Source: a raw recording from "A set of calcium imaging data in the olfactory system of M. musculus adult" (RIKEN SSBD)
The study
Two-photon GCaMP imaging in living adult mice of sensory neurons, their axon terminals in glomeruli, and mitral/tufted cells. The collection was made to compare activity during nasal airflow (natural breathing, artificial sniffing or continuous flow) and during odors at several dilutions.

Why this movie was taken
It is one trial of a benzaldehyde/valeraldehyde series under periodic or continuous airflow. Here the labels suggest valeraldehyde 1:100 with continuous airflow; the odor itself may be pulsed. The signal is inferred to come from mitral/tufted cell dendrites in glomeruli; GCaMP variant not recorded. Both panels show the same 509 x 24 µm strip (0.66 µm per displayed pixel). Top: gray fluorescence, lightly smoothed. Bottom: dF/F against the mean of 47-52 s, 4 µm blur: black no change, red +30%, yellow +80%, white +150% or more, blue -25%, cyan -50%. There are 207 frames, 0.106 s apart, each the mean of 3 scans, covering 47.0-68.8 s of a 76 s recording. Stimulus times are not recorded; odor onset near 54 s is inferred from other trials and may not hold here. There is no breathing trace and no motion or bleaching correction, so tissue movement or focus shifts can mimic signal changes.

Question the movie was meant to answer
Does fluorescence along the strip change during the trial, and if so where, when and in which direction?

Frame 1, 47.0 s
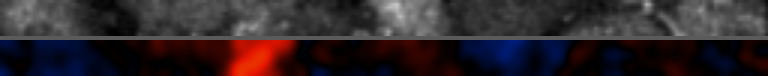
The strip probably crosses several glomeruli of the olfactory bulb, where axons of sensory neurons expressing the same odorant receptor converge on the apical dendrite tufts of mitral and tufted cells. Sensory axons release glutamate onto these tufts, depolarization opens calcium channels, and GCaMP in the dendrites brightens. Periglomerular and short-axon cells shape this drive through local and lateral inhibition, so known responses can go up or down. Because sensory neurons can also respond to the mechanical force of airflow, the trial asks how odor, here probably valeraldehyde, acts on tufts already receiving continuous-flow input.

The tufts are not silent before the presumed odor. Textured bright patches separated by dimmer gaps fit neighbouring tufts, though resting brightness reflects GCaMP level and focus as well as calcium. One domain about 40 µm wide stands roughly 25–35% above its own 47–52 s mean, while most of the strip is near baseline and another stretch is about 5% below it. Such confinement suggests a spontaneous or airflow-driven calcium rise in one glomerulus or part of one, probably without shared drive to its neighbours. Since this frame lies inside the baseline window, the rise must be offset by lower values later in that window. A single frame cannot exclude a local focus shift.

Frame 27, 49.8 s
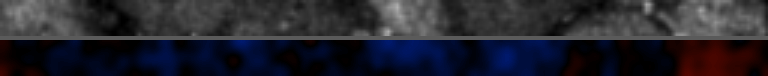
Separate glomerular tufts are firing brief calcium transients before the presumed odor. The domain that was active at 47.0 s falls most of the way to its mean within about 0.4 s, then rises again by about 15% at 48.1–48.2 s together with a 30 µm domain beside it (about 20%), and alone at 49.1 s. These two neighbours are therefore loosely coupled rather than fully independent. At 48.8 s a different tuft about 80 µm wide, until then dim and slightly below its mean, jumps within one 0.1 s step to about 35% (25–45% across its width) and is back by 49.2 s. The rise stops at that tuft's borders while nearby bright spots and a curved process stay put, which favours calcium over a focus shift.

Glomerulus-wide synchrony is known from external tufted cells, many of which burst spontaneously (PMC6620393) and share excitation with mitral cells of the same glomerulus. Such a burst probably explains this event; a volley of sensory input is the alternative.

The low stretch at 47.0 s is this same tuft at rest: its transient raises the baseline mean, so the dip need not mean inhibition. The slight elevation at one end by 49.8 s is near flicker level.

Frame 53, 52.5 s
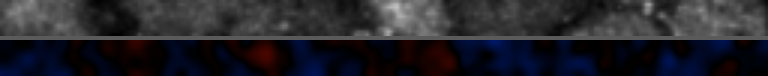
The same 80 µm tuft keeps firing, which makes it an intermittently active glomerulus before the presumed odor. Its calcium rises about 15–30% above its mean at 50.7–50.8 s, is nearly back at 51.1 s and below the mean by 51.6 s, then rises again by only about 10% at 51.9–52.1 s and is gone by 52.3 s. The recurring bursts, 1–2 s apart and filling the tuft to its borders, fit synchronized external tufted and mitral cells. Intrinsic bursting is the likelier pacemaker: in sibling trials with periodic airflow this tuft barely follows the 0.6 s cycle (about 2%), whereas three other tufts on the strip follow it by 12–20%.

The 30 µm domain rises by about 13% at 52.1–52.2 s, as the large tuft's second burst ends; this overlap may be chance. The 40 µm domain beside it sits about 10% low from 50.9 to 51.9 s. Lateral inhibition could do this, but the small neighbour is near baseline for most of that time, so a quiet rest below a mean raised by earlier transients is simpler. Landmarks hold still, so movement is an unlikely cause.

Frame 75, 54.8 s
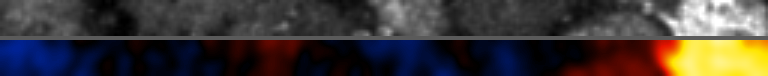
One glomerulus at the far end has now been strongly recruited, probably by the odor. Its tuft, at least 65 µm wide and cut off by the strip's end, is slightly below its mean at 54.6 s, about 35% above it at 54.7 s and roughly 100% above it by 54.8 s, several times larger than the earlier spontaneous transients. The timing fits the inferred onset near 54 s. Sensory axons sharing a sensitive receptor probably release glutamate together, driving its mitral and tufted dendrites. Landmarks hold still, so movement cannot explain this.

The adjacent arc-bordered tuft rises only about 10%, from weak activation of its own or out-of-focus light from its bright neighbour. The opposite end instead slips from its mean to about 8% below it in the same 0.2 s, possibly the start of a suppression.

Before this, the 30 µm domain rises by about 11% at 52.9 s while the 40 µm domain beside it dips to about 14% below its mean through 53.3 s, then rebounds at 53.6 s. Across the pre-odor period these two tend to rise together, so independent bursting explains the moment better than lateral inhibition. The 80 µm tuft gives one more weak burst at 53.1 s and then returns to its usual quiet level, which need not mean inhibition.

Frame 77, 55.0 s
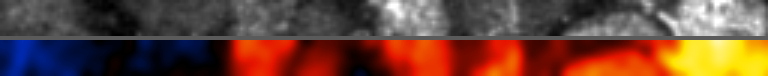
The response has spread from one glomerulus to most of the strip, probably because more receptor types are now driving their tufts. While the far-end tuft holds near 90–100%, the arc-bordered tuft climbs to about 45% and, at 55.0 s, the 40 µm domain, the central tuft and the 80 µm tuft all jump by about 25–30% within one 0.1 s step. Inside the 80 µm tuft one curved, thin process brightens far more than its surroundings, so a single mitral or tufted cell's dendrite is probably driven hardest there. The 30 µm domain reaches only about 15%.

Tufts at different distances rise in the same sample and dim gaps persist, so separate sensory inputs fit better than a wave spreading between neighbours. The 0.2–0.3 s lag behind the far-end tuft probably reflects lower receptor sensitivity, since weaker drive takes longer to depolarize the cells; a shared airflow change remains possible.

The arc-bordered tuft rises within its own border, so out-of-focus light alone cannot explain it. The opposite end keeps sinking, from its mean at 54.6 s to about 10% below it. This fall began with the far-end rise, so it looks like suppression, through inhibition or loss of sensory drive, rather than simple quiet.

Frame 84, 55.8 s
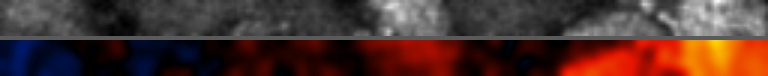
The odor-excited glomeruli now diverge: the far-end tuft and its arc-bordered neighbour fire repeatedly, while the middle domains give mainly one transient. The far-end tuft drops from about 100% to roughly 40% by 55.3–55.4 s, returns to about 100% by 55.6 s and falls to 50% by 55.8 s. The arc-bordered tuft cycles with it, so both probably receive a common rhythm of about 0.6 s. No such rhythm was present before the response, so pulsed odor delivery is a likelier pacemaker than breathing, though bulbar circuits could contribute.

The middle domains differ in timing. The central tuft collapses by 55.3 s, just as the 30 µm domain beyond it peaks near 45%. The 80 µm tuft, which also joined the response, holds about 30% at 55.2–55.3 s and fades by 55.6 s. By then most are near baseline, and only the central tuft recovers weakly, to about 15%. These differences, with landmarks still, argue against a focus shift. Weak input may be cut off by periglomerular or short-axon inhibition, or by receptor adaptation.

The opposite end sinks further, to about 15% below its mean at 55.3 s, and partly recovers by 55.7 s. It is now lower than at any time before the odor, which supports true suppression.

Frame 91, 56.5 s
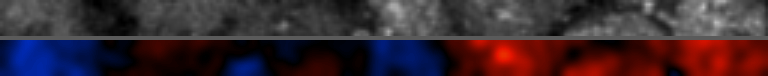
The odor-driven tufts are still pulsing, but each pulse reaches the glomeruli at a different time. The far-end tuft dips to about 25% at 55.9 s, climbs to about 90% at 56.1 s and falls to roughly 15–20% by 56.5 s, with its arc-bordered neighbour cycling in step. Peak spacing still fits a steady 0.6 s rhythm, given sampling every 0.1 s.

The central tuft follows the same rhythm about 0.2 s later: slightly below its mean at 56.0–56.1 s, up about 13% at 56.3 s, and below again by 56.5 s. The opposite end also recovers briefly at 56.3 s, so its low level is interrupted rather than steady, probably weak, late input riding on inhibition or a lowered resting drive.

As these fall, the 80 µm burster beside the arc-bordered tuft rises by about 16% on average, more at its centre, within about 0.2 s. It joined the first odor volley but missed the next two, so occasional recruitment by weak odor input, a resumed intrinsic burst or release from lateral inhibition are all plausible. Stable landmarks make sideways movement unlikely.

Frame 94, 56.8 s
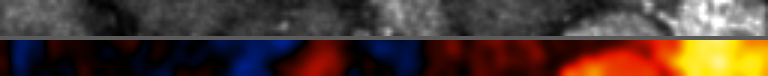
The far-end glomerulus starts another odor-driven pulse. Within about 0.1 s its tuft jumps from 20–25% to roughly 60–85% above its mean, then plateaus near 80–100% through 56.8 s. Fast onset across its width fits synchronous sensory input amplified by tufted and mitral cells. Its arc-bordered neighbour rises in step to 40–50%, about 0.6 s after the last pulse, supporting a shared rhythm.

Weaker glomeruli again lag: a middle-left domain reaches only 20–25% at 56.8 s, while the central tuft stays below its mean. The opposite end recovers to near baseline about 0.2 s after pulse onset, much as in the last cycle. That favours weak, delayed input over inhibition that deepens with each pulse.

The 80 µm tuft is still elevated at 56.6 s, then fades to about 10–15%. Delayed lateral inhibition could cut it short, but its earlier bursts were similarly brief. The dim gap between the two active tufts also rises, probably from their out-of-focus light.

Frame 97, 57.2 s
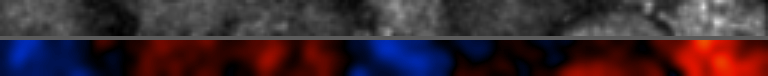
The odor-driven pulse ends in the far-end glomerulus just as a more weakly driven one peaks. The far-end tuft falls from about 85% to roughly 25% above its mean by 57.1 s, then levels off, and its arc-bordered neighbour sinks in step to about 10%. Decay this fast suggests that glutamate drive nearly stops while the dendrites clear calcium.

The 30–35 µm domain next to the central tuft instead climbs from about 15% to 30–40% at 56.9–57.0 s, then fades below 10% by 57.2 s. This lag fits slower recruitment through less sensitive receptors, though this domain also bursts without odor. A broader region beyond it then turns from slightly below its mean to about 10% above.

The central tuft and opposite end reach or slightly exceed baseline at 56.9–57.0 s, then both drop about 10% below it. A trough of weak rhythmic sensory drive or delayed lateral inhibition could explain this. In other work suppressed mitral/tufted calcium nearly always accompanies reduced glutamate input (PMC8059884), which favours the first. Landmarks hold still, making movement an unlikely cause.

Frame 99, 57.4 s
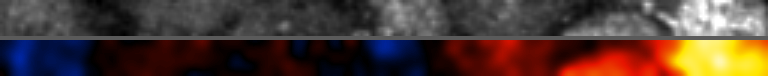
The far-end glomerulus fires its next odor-driven pulse, about 0.6 s after the previous onset, so the shared rhythm holds. Its tuft jumps from roughly 25% to nearly 80% above its mean within one 0.1 s step, then gains only slightly, to about 90%, by 57.4 s. This fast rise and early plateau fit a synchronous volley of sensory input. The peak is close to the previous one, so there is little adaptation between these volleys. The arc-bordered neighbour climbs in step, to about 35%; the dim gap between them probably brightens from their spilled light and the map's blur.

The 80 µm tuft rises by about 10–15% with this pulse instead of after it, which weakens the idea that release from lateral inhibition lets it fire. Weak odor input or a coincident intrinsic burst is also possible.

The middle-left domains fade toward baseline, not yet recruited. The central tuft's dip shrinks to a few percent while the opposite end is still about 7% low. Both are at their low point while the far-end tuft peaks, the reverse of what light spilling from it would give.

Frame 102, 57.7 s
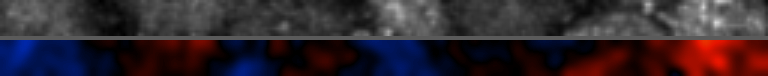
The odor-driven pulse shuts off in the far-end glomerulus while weaker glomeruli are briefly excited within the same cycle. The far-end tuft is down to about 70% above its mean at 57.5 s, about 45% at 57.6 s and roughly 20% by 57.7 s. Its arc-bordered neighbour sinks to about 5–10% and the 80 µm tuft returns to baseline, as expected if sensory glutamate release stops and the dendrites clear calcium.

The central tuft swings from about 10% below its mean at 57.3 s to 5–15% above at 57.5 s, and is below again by 57.7 s. The opposite end recovers to just above its mean at the same moment and falls back with it. Their shared lag of about 0.2 s fits weak, late input followed by inhibition or withdrawn drive. Landmarks do not shift in step with these cycles, so sideways tissue movement is unlikely.

The 30–35 µm domain does not repeat its 56.9 s peak, staying below 10%, so weak input probably does not recruit it on every cycle.

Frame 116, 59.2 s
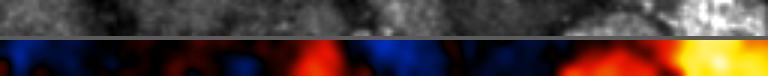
The far-end glomerulus keeps firing odor-locked pulses with little sign of tiring, so its sensory input shows little adaptation. Its tuft peaks at about 90–95% above its mean at 57.9–58.0, 58.5 and 59.2 s and sinks to roughly 15–25% between, keeping the 0.6 s rhythm. The arc-bordered neighbour follows every cycle, swinging from about 5% up to 25–35%. The incomplete troughs fit calcium left over from one volley to the next, or weaker drive that persists between them.

The 35 µm domain next to the central tuft then jumps from near baseline at 59.0 s to about 27% at 59.2 s, after little response to the two preceding pulses. Occasional recruitment by weak odor input is plausible, but so is a spontaneous burst.

The central tuft and opposite end cycle together: both are about 10% low in the troughs and early rises of the far-end tuft, and both return to near their means around 58.1 and 58.7 s, about 0.2 s after each volley begins. In sibling trials with periodic airflow these same two tufts follow each air pulse before odor, so they are probably airflow-driven. Odor pulses, or small flow changes that come with them, may periodically withdraw that drive; lateral inhibition is also possible.

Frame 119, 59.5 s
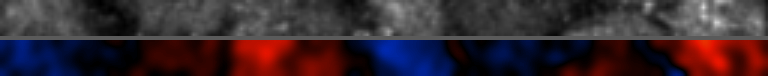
The odor-driven pulse ends in the strongly driven glomeruli while a weaker one is still being recruited. The far-end tuft falls from about 90% above its mean to roughly 17% by 59.5 s, fastest after 59.3 s, and its arc-bordered neighbour sinks to about 5%, as expected when glutamate drive stops and calcium clears.

The 35 µm domain drops from about 27% to 11% while the neighbouring middle-left tuft climbs steadily from baseline to about 18%. Their opposite courses and separate borders suggest two glomeruli reached at different delays. The middle-left tuft's late rise again fits slow recruitment by weak odor input, though a spontaneous burst remains possible.

The central tuft recovers to its mean at 59.3–59.4 s and then falls about 10% below, while the opposite end briefly rises about 6% above its mean and also falls. This shared rebound, repeated from cycle to cycle, fits weak rhythmic input, with inhibition or withdrawn drive between pulses.

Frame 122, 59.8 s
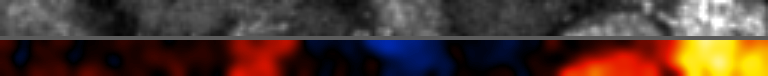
The far-end glomerulus receives its next odor-driven volley, and the rhythm holds at about 0.6 s. Its tuft starts up from roughly 18% above its mean to 37% at 59.6 s, jumps to about 82% at 59.7 s and then plateaus, so the volley probably began during the 59.6 s sample. The arc-bordered neighbour rises in step, from about 5–10% to 30–35%. The peak is slightly lower than the first ones, which were near 100%, so adaptation is mild.

The opposite end stays about 8% low through 59.7 s, then reaches slightly above its mean at 59.8 s, again lagging the pulse. This repeated delay favours weak phasic input over steady inhibition. The central tuft is still about 7–10% low, so it has not yet recovered in this cycle; weaker input or local inhibition could hold it back.

The 35 µm domain fades to baseline, while the middle-left tuft dips to about 12% and returns to near 20%, perhaps the start of its delayed recruitment. The 80 µm tuft remains quiet, so its firing is not reliably tied to these pulses.

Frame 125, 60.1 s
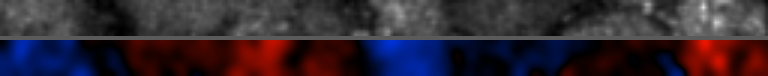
The odor-driven volley ends in the far-end glomerulus, and its calcium clears about as far as in the lower of the earlier troughs. Its tuft falls from about 80% above its mean to roughly 13% by 60.1 s, against 15–25% in the recent troughs, and the arc-bordered neighbour sinks with it to near baseline. This single, slightly deeper trough is too close to the others to show that sensory drive between pulses is weakening. The outer part of the tuft falls somewhat ahead, near 44% at 59.9 s while the inner part is still about 62%, so drive or calcium clearance probably differs among dendrites, or two glomeruli adjoin here.

The middle-left tuft holds near 20% through 60.0 s before easing to about 15%, again outlasting the strong pulse, as slow, weak input would. The opposite end peaks about 8% above its mean at 59.9 s, then drops to 9% below, while the central tuft recovers to just below its mean before falling to about 12% below. Withdrawn drive or delayed lateral inhibition fits both; stable landmarks argue against sideways movement.

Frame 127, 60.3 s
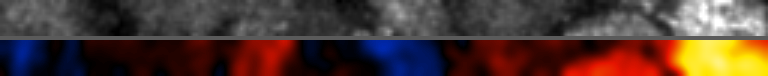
The next odor-driven volley, the tenth, reaches the far-end glomerulus on the same 0.6 s schedule. Its tuft leaps from about 13% above its mean to about 57% by 60.2 s, then reaches roughly 85% by 60.3 s. The peak is only about 15% smaller than the first one, so sensory drive is still strong and adaptation mild. The outer part rises in the same 0.1 s step but stays somewhat weaker, which suggests shared input with uneven drive or dendrite density and weakens the two-glomeruli idea.

The arc-bordered neighbour climbs in step, from near baseline to about 30%. The 80 µm tuft edges from slightly below its mean to about 9% above, perhaps weak odor drive or light from its neighbours.

The middle-left tuft holds near 15%, probably sustained by leftover calcium or weak input. The central tuft remains about 8% low and the opposite end about 4% low, though both dips shrink, consistent with weak input arriving late or inhibition fading.

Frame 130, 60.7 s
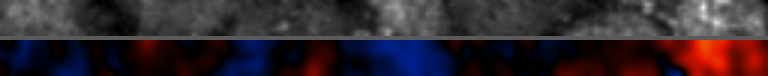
The odor-driven volley ends, and calcium falls across most of the strip, in weakly and strongly driven glomeruli alike. The far-end tuft is near 80% above its mean at 60.4 s, drops to about 50% at 60.5 s and to roughly 20% by 60.7 s. Its arc-bordered neighbour sinks from about 30% to 5%, as expected when glutamate release stops and the dendrites clear calcium.

The opposite end again follows late, rising from about 5–10% below its mean to 9% above at 60.4–60.5 s, then dipping below again. The central tuft's deficit shrinks to a few percent, then returns to about 10%, so both probably receive weak, delayed phasic input.

The middle-left tuft fades from about 15% to 5% below its mean with no delayed peak, so its earlier level was probably leftover calcium and this volley failed to recruit it. Delayed lateral inhibition, withdrawn airflow drive or a return to its usual quiet level could explain the small undershoot. The dips occur at different moments in different tufts, which argues against one shared focus change.

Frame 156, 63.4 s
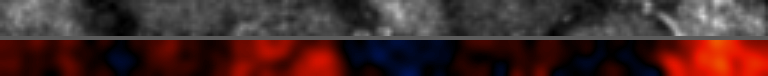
The shared odor-locked pulsing stops, probably because the odor ended. After ten volleys 0.6 s apart, an eleventh, due near 60.9 s, never arrives. The far-end tuft instead falls to about 14% below its mean at 61.1 s, deeper than any odor-period trough, then climbs smoothly from 61.4 s to 35–40% by 62.1 s, holds there until 63.3 s and eases to 30%. No 0.6 s pulses ride on this rise. Its arc-bordered neighbour, previously its partner every cycle, stays slightly below its mean. This fits loss of pulsed sensory drive and brief inhibition, then rebound or residual odor input confined to one glomerulus. In a sibling trial with the same odor and airflow the far-end tuft also pauses and rises slowly again, so a chance focus change is an unlikely cause.

The 80 µm tuft resumes bursts of about 10–15% at 61.6 and 62.5 s and a weaker one at 63.2 s, resembling its pre-odor activity. The two middle-left domains differ at 61.1 s but rise together by about 10–20% at 61.6, 62.6 and 63.4 s, weakening the idea that they inhibit each other. The central tuft stays 10% low until about 62 s and then recovers to within 5%, so odor-linked suppression or lost drive outlasts the pulses.

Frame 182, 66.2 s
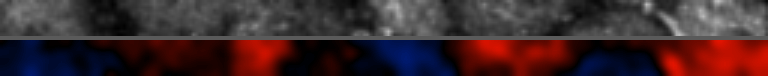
The far-end glomerulus carries a slowly waning after-response, while its neighbours return to brief bursts like those before the odor. Its tuft slides smoothly from about 30–35% above its mean at 63.8–64.0 s to 16–20% by 65.7 s and stays near 20% to 66.2 s. Calcium left these dendrites within 0.2–0.3 s between odor pulses, so this slow decline needs continuing drive. Lingering odor is the likelier source: in sibling trials with periodic airflow the after-response comes as one large pulse per air pulse, which prolonged depolarization alone would not give. The arc-bordered partner stays near or below its mean, so that drive is not shared.

The 35 µm domain holds about 15% around 64.0 s, fades, jumps to about 20% at 65.7 s and is back near baseline by 66.2 s, when the adjoining middle-left tuft rises to about 16%. Their rises at different moments fit two glomeruli bursting independently, or alternating through local inhibition. The 80 µm tuft, quiet since 63.4 s, bursts across its width to about 15% at 65.4 s and again at 66.2 s, 0.7 s later, probably intrinsically. The central tuft remains mostly 5–10% low.

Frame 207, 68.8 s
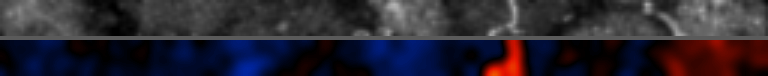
A single neuron's dendrite now fires within an otherwise quiet glomerulus. At 68.7–68.8 s a thin, branching process inside the 80 µm tuft more than doubles in brightness while the tuft around it stays at or slightly below its mean. The same process fired just as strongly at 66.3 s, during the tuft's burst, then faded over about 0.5 s, outlasting the surrounding dendrites. It is the process that stood out in the first odor volley at 55.0 s. Neighbouring landmarks stay sharp, so a focus shift is unlikely. Action potentials spreading into one mitral or tufted cell's dendrite would explain this; the cell's identity is uncertain. In other work sister mitral/tufted cells of one glomerulus respond differently despite shared input (PMC5890244).

The whole tuft also bursts at 67.4 s, to about 20% without this process standing out, and more weakly at 68.3 s, so its bursts probably recruit many cells together, with this one joining some and sometimes firing alone.

The far-end after-response keeps waning, from about 20% to 10%, without pulses, as expected if lingering odor is fading. The middle-left tuft sinks from about 15–20% to 5–10% below its mean by 68.4 s, and the central tuft stays mostly a few percent low, so activity has not fully returned to its starting pattern.

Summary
Sensory axons sharing a receptor converge on one glomerulus and excite its mitral/tufted dendrites, where calcium entry brightens GCaMP; local interneurons shape that drive. Before the presumed odor (47–54.6 s), single glomeruli fired brief transients: a 40 µm domain at 47.0 s, then an 80 µm tuft every 1–2 s from 48.8 s. From 54.7 s the far-end tuft jumped to about 100% above its mean, and most other tufts, including the 80 µm one, rose within 0.3 s, while the opposite end sank. Ten far-end pulses followed, 0.6 s apart, shared by the arc-bordered neighbour and only about 15–20% smaller at the end, probably driven by pulsed odor. Weaker domains joined late or unreliably. The central tuft and opposite end sat about 10% low and recovered briefly about 0.2 s after each pulse began. After 60.7 s the pulses stopped. The far-end tuft dipped, then rose smoothly and slowly waned, its partner stayed quiet, and local bursts returned. At 68.8 s one dendrite lit up alone.

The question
Yes, fluorescence changes, and the movie answers where, when and in which direction clearly for the strongest responses. The far-end tuft and its arc-bordered neighbour rise from 54.7 s and pulse until about 60.7 s. The middle domains rise once at 55.0–55.4 s, then weakly and intermittently. The central tuft changes sign, about 30% up at 55.1 s, 15% up at 55.8 s, then mostly 5–10% low until about 62 s. The opposite end falls to about 15% below its mean by 55.3 s and cycles between there and slightly above its mean. These decreases are small, but a sibling trial with the same odor and airflow repeats them and landmarks move by less than 1 µm. Under continuous flow the 0.6 s rhythm is absent before the odor and after the pulses end, so it belongs to the odor delivery rather than breathing. Without stimulus times or a no-odor trial, odor cannot be separated from small airflow changes that accompany each pulse.

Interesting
1. One branching process fires at 55.0 and 66.3 s within its tuft's responses, then without its glomerulus at 68.8 s. One mitral or tufted cell may spike independently of its sister cells, which are known to respond differently despite shared input (PMC5890244). I am confident that the process brightens, but not of its cell type. Sparse labelling with a patch recording, or tracing the dendrite to its soma, would test this.

2. The opposite end and central tuft are low as each far-end pulse rises and recover about 0.2 s later. In sibling trials with periodic airflow these two tufts follow each air pulse before odor, so odor pulses may withdraw airflow-driven input. Other work found that suppressed mitral/tufted calcium nearly always goes with reduced glutamate (PMC8059884), though lateral inhibition remains possible. My confidence is high for the pattern and low to moderate for the cause. Glutamate imaging with a flow sensor, with and without GABA-receptor block, would help.

3. Two glomeruli that pulse together uncouple near 61 s, and only the far-end one keeps a slow after-response. In the periodic-airflow siblings that after-response arrives as large pulses locked to the air pulses, so lingering odor at a more sensitive receptor is likelier than self-sustained depolarization. My confidence is high for the uncoupling and moderate for the cause. Imaging sensory axon terminals alongside the dendrites, with measured odor concentration, would separate these explanations.

